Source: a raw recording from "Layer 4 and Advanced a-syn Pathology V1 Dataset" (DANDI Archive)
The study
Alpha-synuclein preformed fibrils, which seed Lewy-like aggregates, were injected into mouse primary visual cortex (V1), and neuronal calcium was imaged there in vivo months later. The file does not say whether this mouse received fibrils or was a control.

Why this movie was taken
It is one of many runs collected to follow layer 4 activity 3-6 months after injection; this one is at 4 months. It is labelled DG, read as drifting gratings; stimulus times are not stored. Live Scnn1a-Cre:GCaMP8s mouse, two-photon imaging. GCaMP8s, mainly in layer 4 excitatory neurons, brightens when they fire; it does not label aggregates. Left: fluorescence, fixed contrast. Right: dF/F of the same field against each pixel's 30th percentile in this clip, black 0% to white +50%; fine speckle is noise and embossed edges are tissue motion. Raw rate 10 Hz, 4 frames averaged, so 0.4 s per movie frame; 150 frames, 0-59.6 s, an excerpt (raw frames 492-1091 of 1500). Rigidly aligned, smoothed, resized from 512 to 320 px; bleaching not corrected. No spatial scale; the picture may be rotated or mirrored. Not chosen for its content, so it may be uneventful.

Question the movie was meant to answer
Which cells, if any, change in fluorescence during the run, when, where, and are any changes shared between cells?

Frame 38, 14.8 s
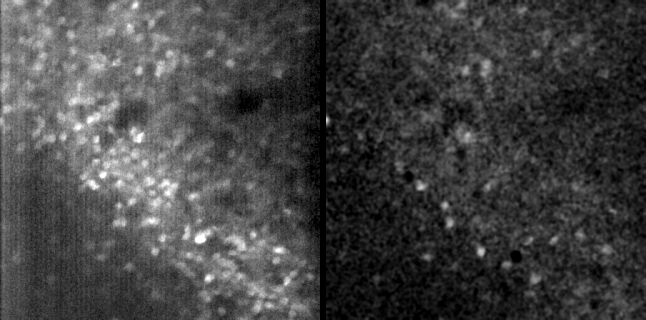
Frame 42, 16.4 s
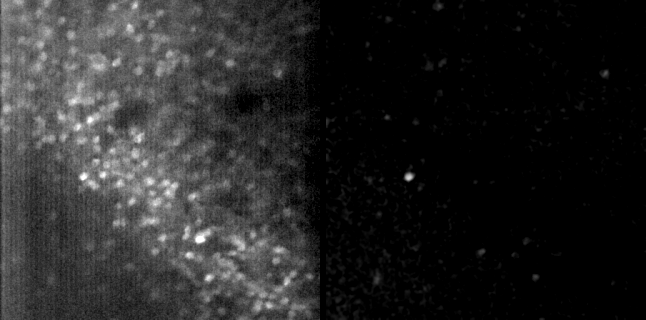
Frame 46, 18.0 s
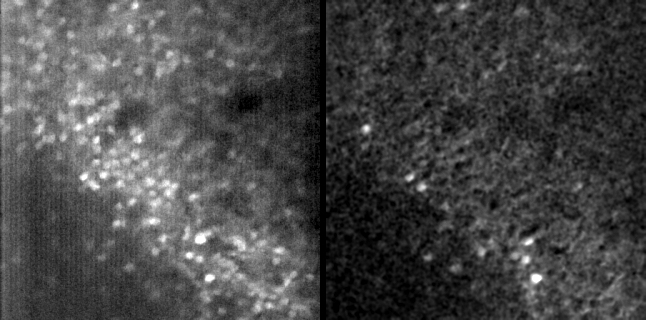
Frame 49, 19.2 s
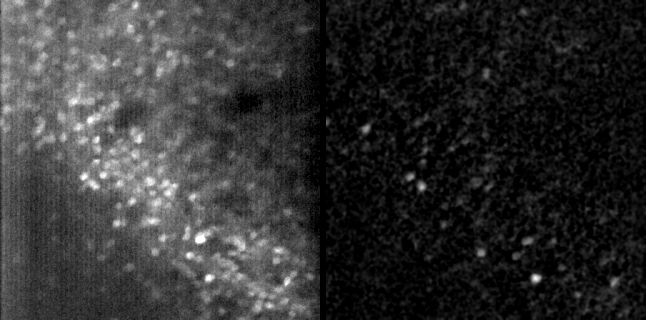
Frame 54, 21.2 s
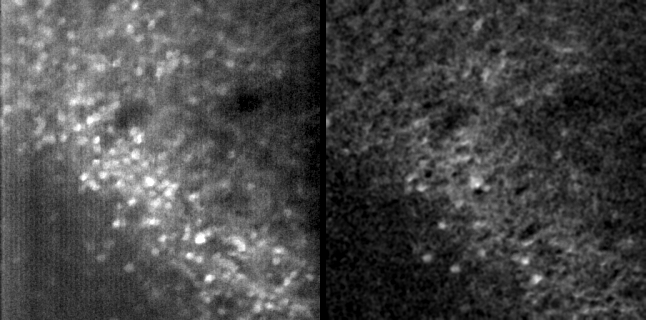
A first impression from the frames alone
Two distant neurons share a dip below baseline and two bursts about 12 s apart. Seen: at 14.8 s both positions are round, soma-sized dark holes in a lifted surround. At 16.8 s both are bright, and from 27.2 to about 31.6 s both are bright again while nearly all neuropil is dark. The notes describe these as separate events, but positions match one and the same two cells. Inference: co-tuned neurons, kept low during a non-preferred stimulus and driven at a preferred one. The 12 s gap equals the first interval of the isolated neuron. A focus shift explains a dip and rise less well when the second joint burst comes with dark surroundings and in raw fluorescence.

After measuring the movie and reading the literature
Two distant neurons brighten together; shared dip doubtful
Two well-separated visual-cortex neurons brightened at nearly the same time three times in a minute, probably through some shared input whose source is unknown, but the matching dark holes seen beforehand are not a shared fall in signal.

First, what cannot be settled: co-tuning needs stimulus times, which are not stored, and the same cells on another run, which the other two movies of this mouse do not show. The claim below covers one pair of cells in one 60 s excerpt.

Two neurons on the layer 4 band, 132 pixels apart, are the same cells in the dark holes and the later bursts, as the first reader said. They brighten near 15-16 s, 26-28 s and 47-49 s, in raw fluorescence, without lateral motion. In the second event B rises from an already raised level, and in the third A is brief while B lasts.

The shared dip is not supported. The panel is clipped at zero and referred to the 30th percentile, so a still soma in a lifted surround becomes a hole. A is at the same corrected level as in its other quiet stretches while its neuropil is up 8%. B is different: it is truly low, but over frames 20-38, not briefly, and it is lower than in its later quiet, which a display effect does not explain. At frames 37-38 these are the only two of 92 cells so low against neuropil, so the coincidence of holes is unusual in that frame, although shared holes occur in all six movies, including the spontaneous one.

Is the joint timing special? The plain correlation, 0.46, is only at the 96th percentile, and the 82nd with neuropil correction. A slow trend hides some of it: detrended, it is 0.69 and the 99.8th percentile. Ten of 4,186 pairs reach that, against 0.26 expected from circular shifts, and A-B is one of four pairs sharing three onsets, more than in any of 40 shuffles. Against this, the pair was picked by eye, and some pair does as well in 24% of shuffles (30% with neuropil correction), so A-B alone is not significant, and detrending was chosen afterwards. The field, rather than this pair, carries the evidence for shared drive.

I commit to partly shared drive of unknown source at about 65%, coincidence at about 30%. Arousal, grating drive and slow focus change are not separated. The 12 s gap shows no stimulus clock: A's own autocorrelation at 12 s is weakly positive, B's negative, and the pooled phase test is diffuse. Coactive V1 neurons are known (PMC8376248); what is left is one example in a layer 4 mouse of unknown treatment. The full 1,500 raw frames with the stimulus log and a repeated run of this field would decide it.

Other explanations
1) Co-tuned neurons, suppressed by a non-preferred grating then driven by a preferred one (first reader). The deciding test, alignment to grating direction, cannot be run: no stimulus times. About 15% for co-tuning, about 5% for co-tuning with true suppression of both. For: detrended r, three near-joint onsets; B's early level is truly low. Against: A is not low relative to its other quiet stretches; lag about 0.4-1.4 s and unequal durations; autocorrelation near 12 s is 0.18 for A at 12 s but -0.16 for B at 12 s, cell mean 0.02. The pooled onset-phase test exceeded the nominal 0.14 at 12 s (0.17) but also at many other periods, most at 3 s (0.26), so it neither shows nor excludes a clock.
2) Shared arousal or behaviour: about 30%, inside the shared-drive 65%; running and pupil were not supplied. The field has an excess of correlated pairs, which favours it; removing the population mean leaves 0-33 s r 0.76 but lowers whole-run r to 0.40.
3) Chance overlap of two long active spells: about 30% (family-wise shuffles above).
4) Focus change or bleed-through: about 5%; registration and template match normal, local neuropil does not follow, but there is no structural channel. B's slow rise in level between early and late quiet could be focus drift.
5) Fibril effect: cannot be tested; treatment unknown.

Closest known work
Nearest: PMC8376248 (opened in passages), coactive ensembles in V1 under spontaneous and grating conditions, defined by significant pairwise coactivity. Same: coactive V1 neurons. Differs: layer 2/3, multi-plane, weeks, known stimulus times. What is left as new is one example pair in a layer 4 targeted mouse. PMC8643497 (opened in passages): fibril-seeded S1, pair correlations against circular-shift shuffles, raised only during whisking; same measure and null, different area, seeding and age. PMC5519560 (opened in passages): grating-driven V1 neuropil coherent over at least 200 um, contamination scale about 0.6; supports the lifted surround and the correction; layer 2/3. PMC6971207 (opened in passages): Scnn1a-Cre layer 4 calcium responses to gratings; same cell class, no paired dips in the passages read. PMC5823956 not opened (abstract): neuropil decontamination.

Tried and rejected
My first draft leaned to coincidence; the detrended correlation and shuffle counts went against that and the weight was moved to shared drive. It also said B was simply on its quiet floor; B is lower early than in later quiet, so that was narrowed. 'Only two cells up in both windows' was dropped after a search over windows (31 pairs, null 28-44). A steady lead of A over B is unsettled: two timing methods disagree at event 2. Lateral motion rejected. Same pair in other runs: fields differ. Limits: automatic round ROIs not checked one by one; quadratic detrending was chosen after seeing B's late sustained activity and raises r; 0.7 neuropil factor assumed, while quiet-frame slopes were 1.3 and 2.0 in pixel units. Processing: 4-frame averaging and resizing cannot create joint bursts in two distant somata, but blur onsets below 0.4 s; zero clipping and the 30th-percentile baseline did produce A's hole; the 60 s excerpt sets that baseline and leaves three events, too few for tuning.

